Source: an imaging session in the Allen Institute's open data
# One picture for minutes on end: inhibitory neurons in the visual cortex of an impatient mouse

This mouse was learning to lick when a flashing picture changed, and it could not wait. It began licking about every three seconds, and each early lick postponed the next change. In an hour the picture changed only 78 times. A typical picture was flashed 47 times in a row, and one was flashed 269 times, for more than three minutes.

That impatience produced an unplanned experiment on what cortical inhibition does when the same sight keeps returning. The inhibitory neurons of primary visual cortex burst once at each new picture, then settled within seconds into a pattern specific to that picture and held it almost undiminished, in the longest runs for minutes. Two of the eight pictures left the network in a state partly resembling that under a blank screen. And the burst, though it marked real changes reliably, was absent from hundreds of the mouse's mistaken licks.

## The cells and the task

Cortical inhibitory neurons, or interneurons, come in several families. From other work, parvalbumin cells inhibit the cell bodies of excitatory neurons, and somatostatin cells inhibit their dendrites. Cells making vasoactive intestinal peptide (VIP) mainly inhibit other interneurons. Layer 1, just under the surface, has its own interneurons, which sit among long-range inputs from the rest of the brain.

Here all these families were targeted with the calcium indicator jGCaMP8s, so no cell's family is known. The recording covered 580 cell bodies in eight planes of a column 400 µm wide, in a male mouse nearly four months old. Of these, 146 lay at depths corresponding to layer 1 (38–76 µm), 198 in upper layer 2/3 (120–192 µm), and 236 deeper (246–302 µm). Activity is given as a percentage of each cell's baseline fluorescence, and differences as percentage points.

Natural pictures appeared for a quarter of a second, separated by half a second of grey. A lick within 0.75 seconds of a change earned a reward, and five changes were rewarded automatically. This was the training stage at which natural pictures replace gratings. The mouse ran on a disc for about 70% of the hour and spoiled 93% of trials by licking early. It did nevertheless see the changes. After three seconds without licking, it licked at 80% of new pictures and 37% of repeats.

## Each picture sets a standing pattern that barely fades

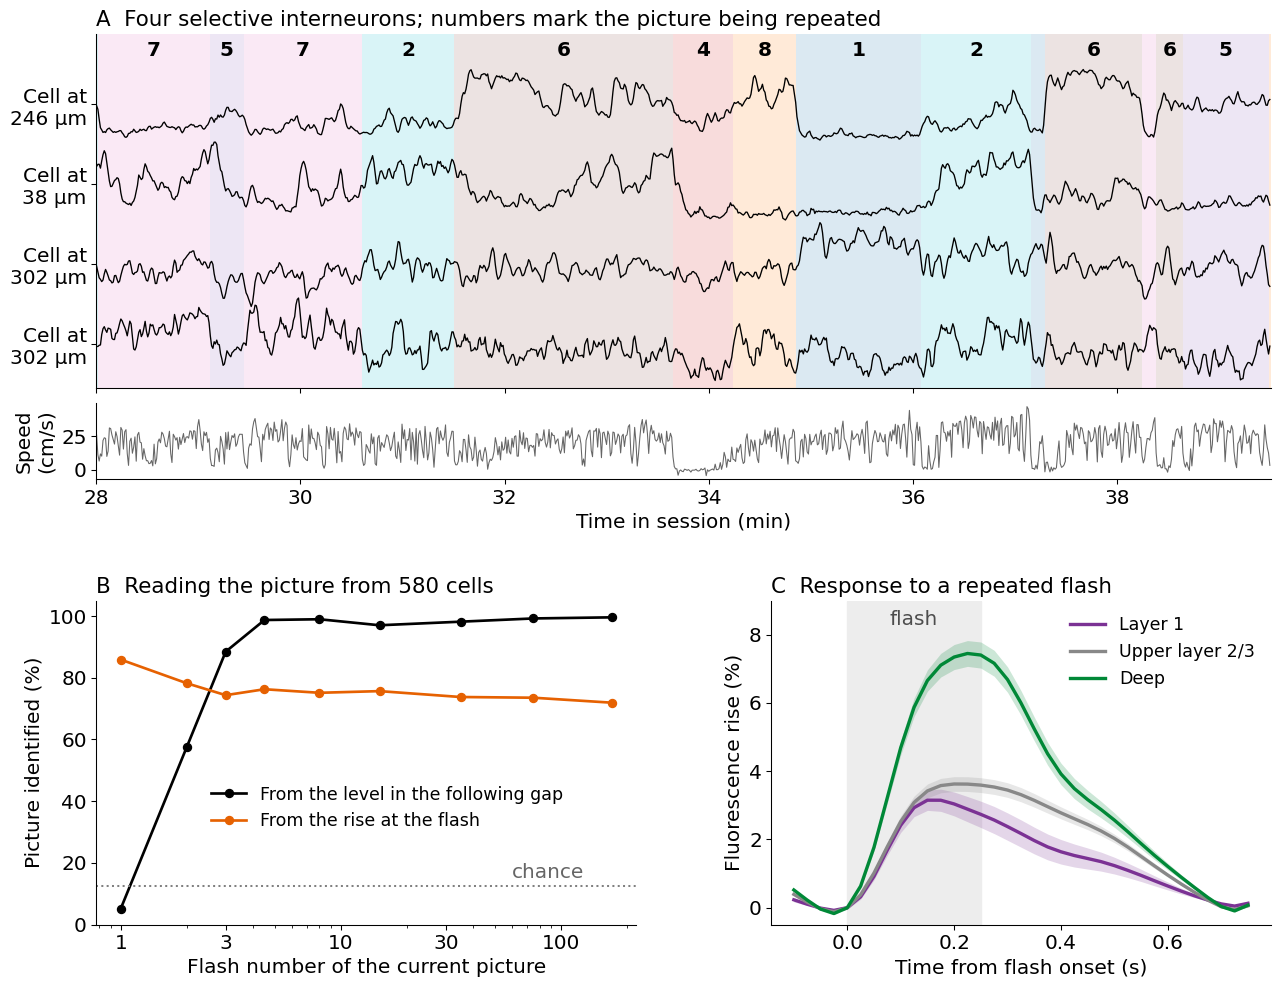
An interneuron's signal had two parts: a quick rise at each flash, and a standing level on which those rises rode. The standing level depended on the picture in 518 cells (89%), after allowing for running, licking and slow drift. Some cells stepped up when a favoured picture arrived and stayed up until it left (panel A).

Together the cells identified the picture even while the screen was grey. From the fifth flash onward, their levels late in a single gap named the right picture 98% of the time, tested on runs of flashes not used to learn the patterns. Chance was 12.5%, and the mouse's movements alone gave 16%. Layer 1 by itself reached 94%. Patterns from the first half hour still gave 92% in the second.

Repetition did little to wear the pattern down. Beyond the hundredth flash, identification was over 99% correct (panel B). In the ten longest runs, the pattern was only about 9% weaker after the hundredth flash than it had been early in the run, and the rise at each flash had slipped from 5.2% to 4.6%.

The standing pattern was also slow to change. The quick rise identified a new picture on its first flash 86% of the time, yet in the gap that followed, the levels still named the old picture 95% of the time. The pattern moved halfway to its new form in 0.8 seconds among deep cells and 1.4 seconds in layer 1, and needed four to five seconds to get nine-tenths of the way.

This looks like a memory of the previous picture, but the likelier explanation is calcium accumulating in cells that each flash drives again. Among cells that followed both, those slow to follow pictures were also slow to follow running (rank correlation 0.46), which points to a property of the cell. With the indicator's decay approximately removed, identification in the gap fell to 60%, and the first gap no longer named the old picture. The secure result is that picture-specific drive to interneurons survives more than a hundred repeats. Whether their firing bridges the gaps remains open.

## Flashes excite most cells, and a minority climb between them

Repeated flashes raised the signal in 505 cells (87%) and lowered it in seven, six of them in layer 1. The rise began within about 50 milliseconds and typically peaked near the end of the flash. Its median size was 5.8% in deep cells and about 2.5% in both shallower groups (panel C shows the somewhat larger averages). That gradient would be expected if deep cells pool more of the excitation ascending from layer 4. The running mouse tended to slow briefly at each flash, but movement did not create the response, since 474 cells still showed it during steady running without licks.

These counts depend on the neuropil, the glowing mesh of axons and dendrites around each cell, which also answered flashes strongly. Under a deliberately severe correction for it, 351 cells were excited and 41 suppressed, 23 of them in layer 1. Either way, excitation dominated and suppression was commonest at the surface.

In well-trained mice, VIP cells are suppressed by familiar pictures and ramp up before each flash, whereas novel pictures excite them (Garrett and colleagues, eLife, 2020). Here only 10 cells peaked late in the gap, or 53 under the severe correction. But about 80, one in seven, dipped after each flash and then climbed toward the next, mainly while the mouse ran. That count rose to about 120 under the severe correction and fell to a dozen with none. Nearly all lay in layer 1 or the deep planes, and few in upper layer 2/3, where VIP cells are common. They may therefore belong to other families, and they do not reveal whether the circuit treated the pictures as familiar.

## Two pictures tip the network the other way

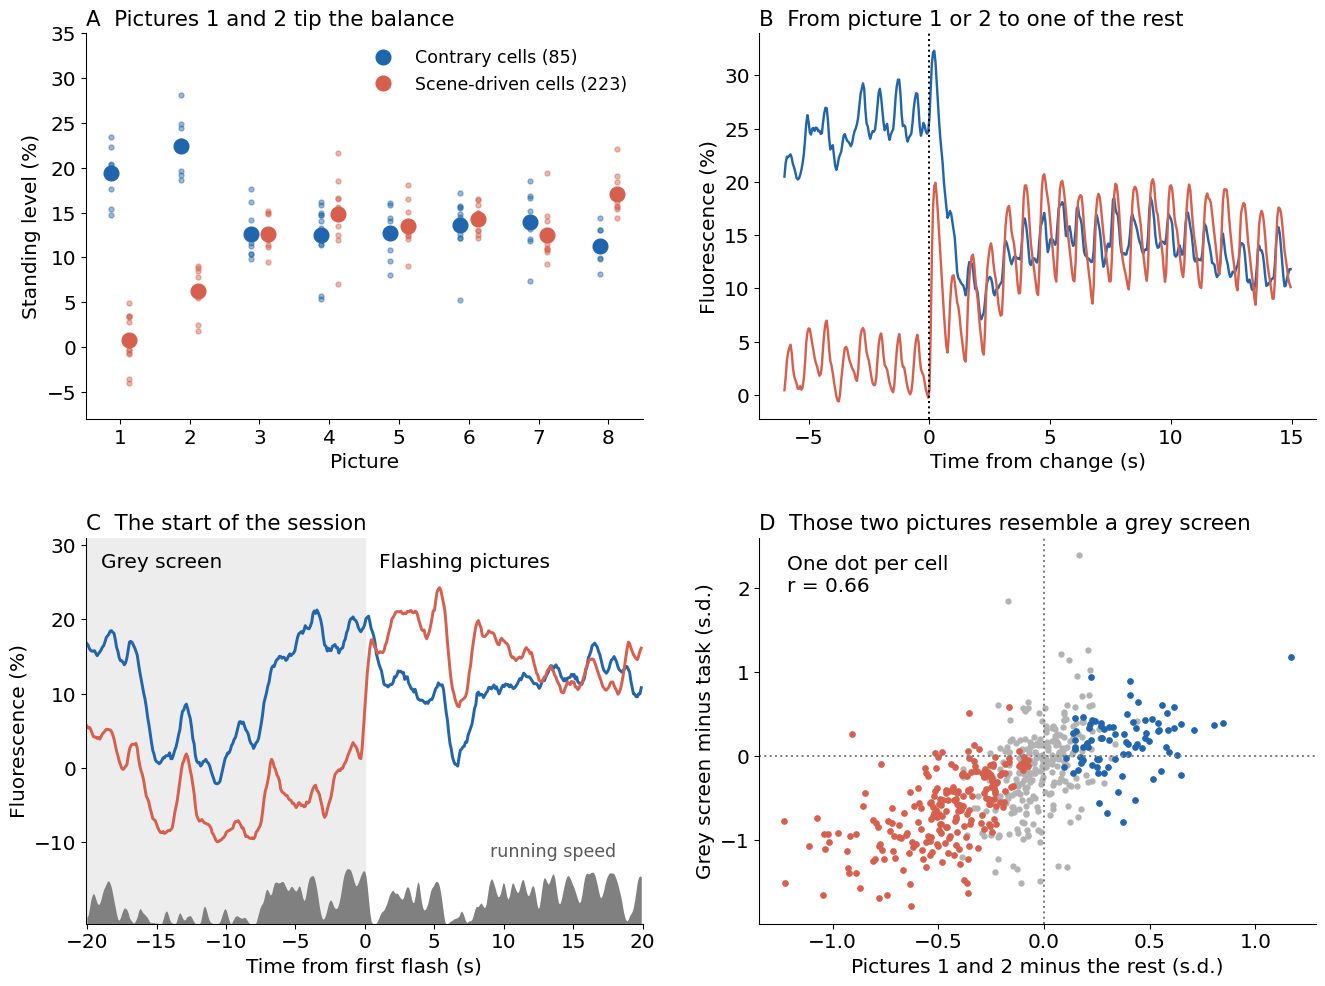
The largest difference among the standing patterns set two pictures, here called 1 and 2, against the other six. During those two, 223 cells (38%) sat lower by a median of 8.9 points; call them scene-driven cells. Another 85 cells (15%) sat higher by 6.6 points; call them contrary cells. When one of the other six pictures arrived, the scene-driven cells climbed, while the contrary cells gave one brief burst and then dropped (panels A and B).

The division was stable. Of 71 contrary cells picked from the first half of the runs, 67 leaned the same way in the second half. The mouse ran equally fast for these two pictures and for most others. The neuropil around contrary cells mostly moved in the opposite direction, and 56 of the 85 showed the effect with no neuropil correction at all.

The two groups differed in another respect. Contrary cells gained twice as much from running as scene-driven cells (13.6 against 6.6 points, with the remaining cells in between), and their flash responses were less than half as large.

Other work suggests a mechanism. VIP cells prefer weak, low-contrast stimuli, somatostatin cells prefer strong ones, and the two inhibit each other (Millman and colleagues, eLife, 2020). Pictures 1 and 2 may have offered little contrast to this patch of cortex, favouring VIP-like cells. This is a guess, since the pictures themselves were not available to inspect.

Some results count against a simple contest between two cell types. The groups were the ends of a continuum. Contrary cells made up 11–17% of each depth band, including layer 1, whereas VIP cells are concentrated in layer 2/3. And with picture and movement accounted for, cells in opposite groups still fluctuated weakly together (mean correlation 0.11, against 0.16 within groups). Shared input apparently outweighed any mutual inhibition.

## With no stimulus, the network partly resembles its state under those two pictures

The session offered 20 seconds of grey screen before the task and about 16 usable seconds after it. Scene-driven cells sat about 14 points below their task level in both periods, allowing for running. Contrary cells stayed within about five points of theirs. With no picture present, they still rose when the mouse ran (panel C).

Across all cells, the shift produced by pictures 1 and 2 predicted the shift produced by grey, with a correlation of 0.66 (panel D). None of 1,000 random regroupings of the runs did as well. The relation held separately before the task (0.52), when no picture had yet been shown, and an hour later (0.62).

The resemblance came mainly from the cells those pictures lowered (correlation 0.58, against 0.17 among those they raised). Contrary cells sat higher under pictures 1 and 2 than under grey, so those pictures were more than blanks. The split between the two sets of pictures made up about a third of the variation among the eight standing patterns. That share may largely reflect how far a picture pushes the network from its resting balance.

Cells that fluctuated together under grey also tended to do so during the task. The two sets of pairwise correlations agreed at 0.37, within the range for equally short stretches of the task itself. They had little to do with shared picture preferences (0.07). Common inputs related to brain state probably organise these fluctuations, although so little grey screen allows only a rough estimate.

## A new picture adds one burst, proportionally largest in layer 1

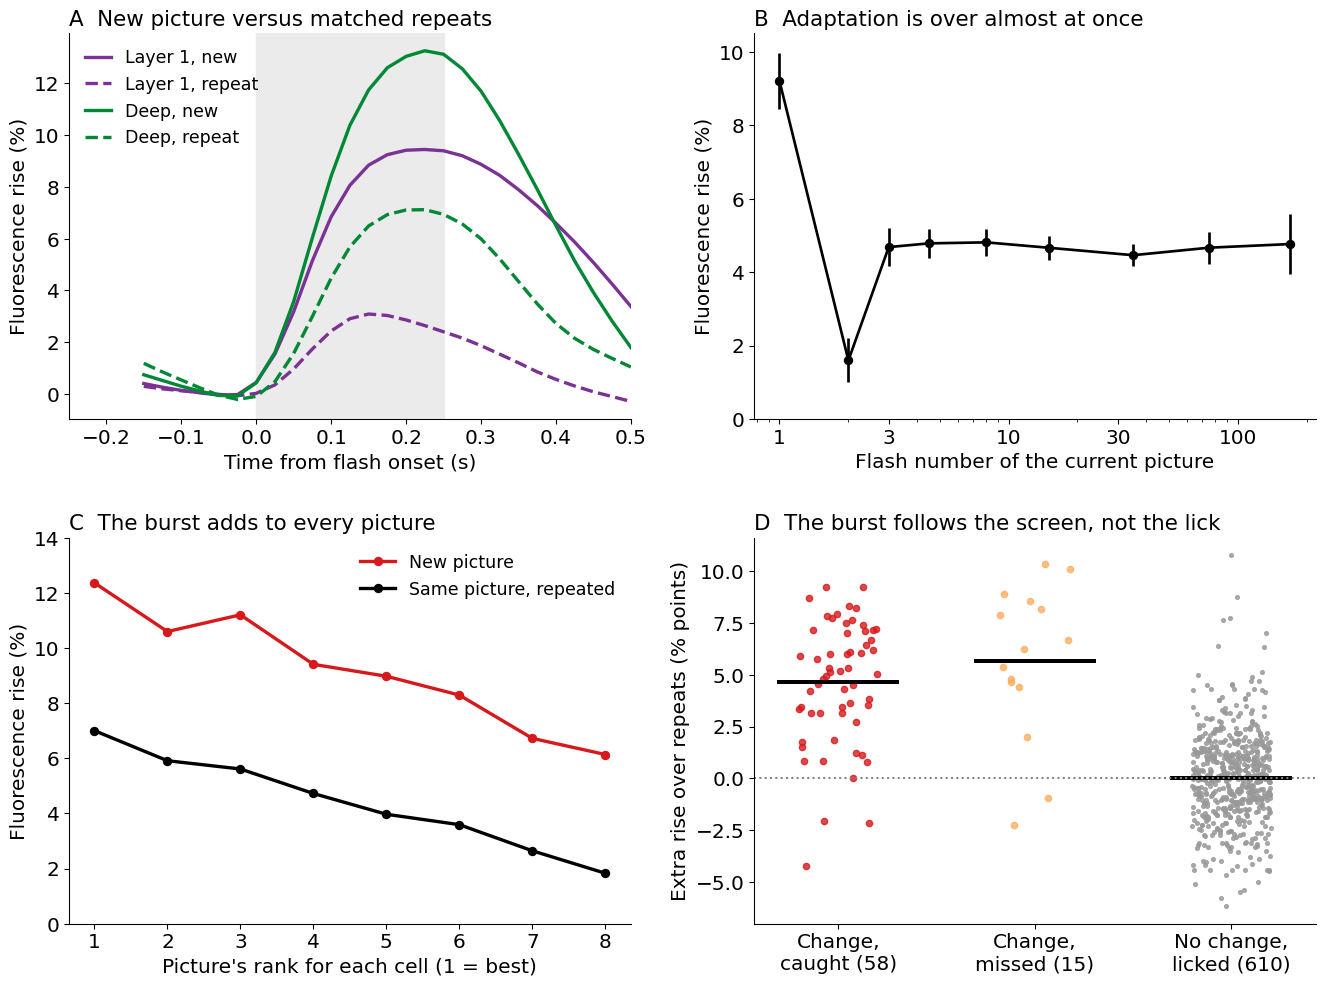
The first flash of a new picture raised the population by 9.2%, against 4.4% for repeats of the same picture at matched running speed. The response was significantly larger in 308 cells (53%) and smaller in five. The doubling was already present about 100 milliseconds after onset, well before the typical lick at 370 milliseconds.

Layer 1 cells responded 3.2 times as strongly to a change as to a repeat (95% interval 2.8–3.6), and deep cells 1.8 times (1.7–2.0). The added amounts were similar, at 5.9 and 5.4 points. Layer 1 stood out because it answered repeats so weakly (panel A). The difference held among the brightest cells, where neuropil matters least. Removing the indicator's decay shrank the ratios to 1.7 and 1.4, and revealed 82 cells that responded less to changes, so the exact sizes depend on the measure.

The burst lasted one flash. The second rise was unusually small, probably because it fell on the burst's decay just as the mouse stopped running. By the third flash the response had reached the size it would keep (panel B). A long wait did not detectably enlarge the burst: it added 4.8 points after runs of 7–20 flashes and 4.9 after runs of 80 or more.

The burst appeared whether or not a cell favoured the new picture. Repeats of a cell's best picture gave a 7.0% rise, and repeats of its worst gave 1.8%. A change added 5.4 points to the first and 4.3 to the second (panel C). With the indicator's decay approximately removed, however, a change multiplied both responses about 1.6-fold, so the burst may well scale with a cell's preference.

Both pictures in a change mattered. The burst averaged 8.1 points after the grey-like picture 1 and 2.4 points after picture 8, which held the scene-driven cells highest. On arrival the order reversed, with about 3 points for picture 1 and 8 points for picture 8. The burst thus partly reflected the step from one standing level to another, although changes among pictures 3 to 8 still added about 5 points.

A plausible mechanism is rapid adaptation in the excitatory inputs that interneurons pool. Any new picture recruits some rested inputs, and more are rested after a weak picture. Models with depressing synapses reproduce both neural responses and errors in this task (Hu and colleagues, PLoS Computational Biology, 2021). Layer 1 interneurons in auditory cortex receive many long-range inputs (Abs and colleagues, Neuron, 2018), so a broadcast alerting signal could also contribute. This session cannot separate the two, or exclude adaptation in the interneurons themselves.

## Mistaken licks come without the burst

If the mouse licked early because this patch of cortex had falsely signalled a change, those licks should have followed a burst. They did not (panel D). On 610 repeated flashes that drew a lick after a pause, the extra response was 0.04 points, with an interval of roughly −0.3 to 0.4. It was 4.6 points on the 58 changes the mouse caught and 5.7 on the 15 it missed, a difference within the noise.

The pattern across cells agreed. Within 150 milliseconds it separated changes from repeats with a score of 0.96, where 0.5 is chance and 1 is perfect. The same pattern separated licked from unlicked repeats at only 0.52. Running speed foretold the mistaken licks better, at 0.69, partly because the mouse was already starting to brake.

Most misses were probably not failures to see. All but one came in the last 22 minutes. The mouse braked on 10 of the 13 missed changes that found it running, as it did on only 7% of unlicked repeats. It licked late on 11 of the 15, eight times within a quarter of a second of the deadline. These interneurons followed the screen rather than the choice. One guess is that the errors arose in circuits that time or withhold action, but neither excitatory cells nor other visual areas were recorded.

## Running lifts most cells, and stopping lowers them

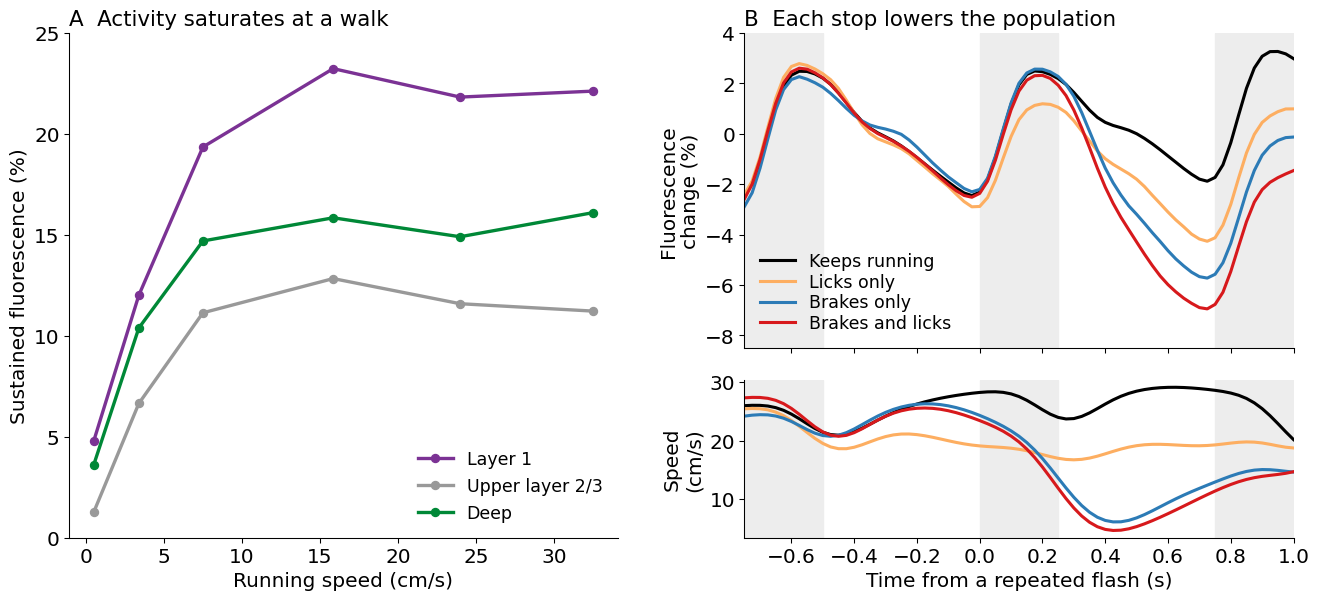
Running raised the standing level in 428 cells (74%) and lowered it in 18. The population went from 3% at rest to 15% at a walk of 5–10 cm/s, and 16% above 30 cm/s (panel A). The fastest running came late in the hour, when levels were generally lower; comparing nearby moments, a walk gave about 70% of the full rise. The cells thus signalled mainly whether the mouse was moving, and more weakly how fast. Flash responses grew far less, by about one point. In the median cell, movement uniquely explained 14% of the flash-to-flash variation in level, and picture identity 9%.

Because the mouse usually braked to lick, its impatience repeatedly pulled the interneurons' activity down. A stop with a lick lowered 412 cells, and the population fell 5.1 points relative to continued running, lagging the wheel by about 0.2 seconds. Braking without licking lowered it 3.8 points, in nearly the same pattern across cells (correlation 0.88). Licking with little braking lowered it 2.3 points, though the mouse was also running more slowly then (panel B). In the seconds after a reward, 340 cells fell and only 16 rose, and movement accounted for at least three-quarters of the average fall.

Locomotion is known to raise activity in VIP, somatostatin and parvalbumin cells alike during visual stimulation (Pakan and colleagues, eLife, 2016). The steep rise at low speeds here fits a switch in brain state, perhaps through acetylcholine, although running and arousal could not be told apart. Movement of the brain is an unlikely main cause, because the effect lagged the wheel and 430 cells still showed it under the severe neuropil correction.

## What lasted the hour

The change burst showed no trend across the session. Responses to repeats during running fell from 7.2% to 6.6% in deep cells between the first and last ten minutes, and from 3.6% to 2.5% in layer 1. The focal plane also drifted most in layer 1, by 9 µm against 3–4 µm at depth, so that larger decline cannot safely be called habituation.

In this one mouse, then, interneuron activity in the upper layers of visual cortex combined a broad lift from moving, a lasting pattern set by the picture, and a single burst when the picture changed. Nearly all the adaptation was over within two flashes. The circuit already carried a dependable change signal in an animal that had yet to learn to wait for the change.

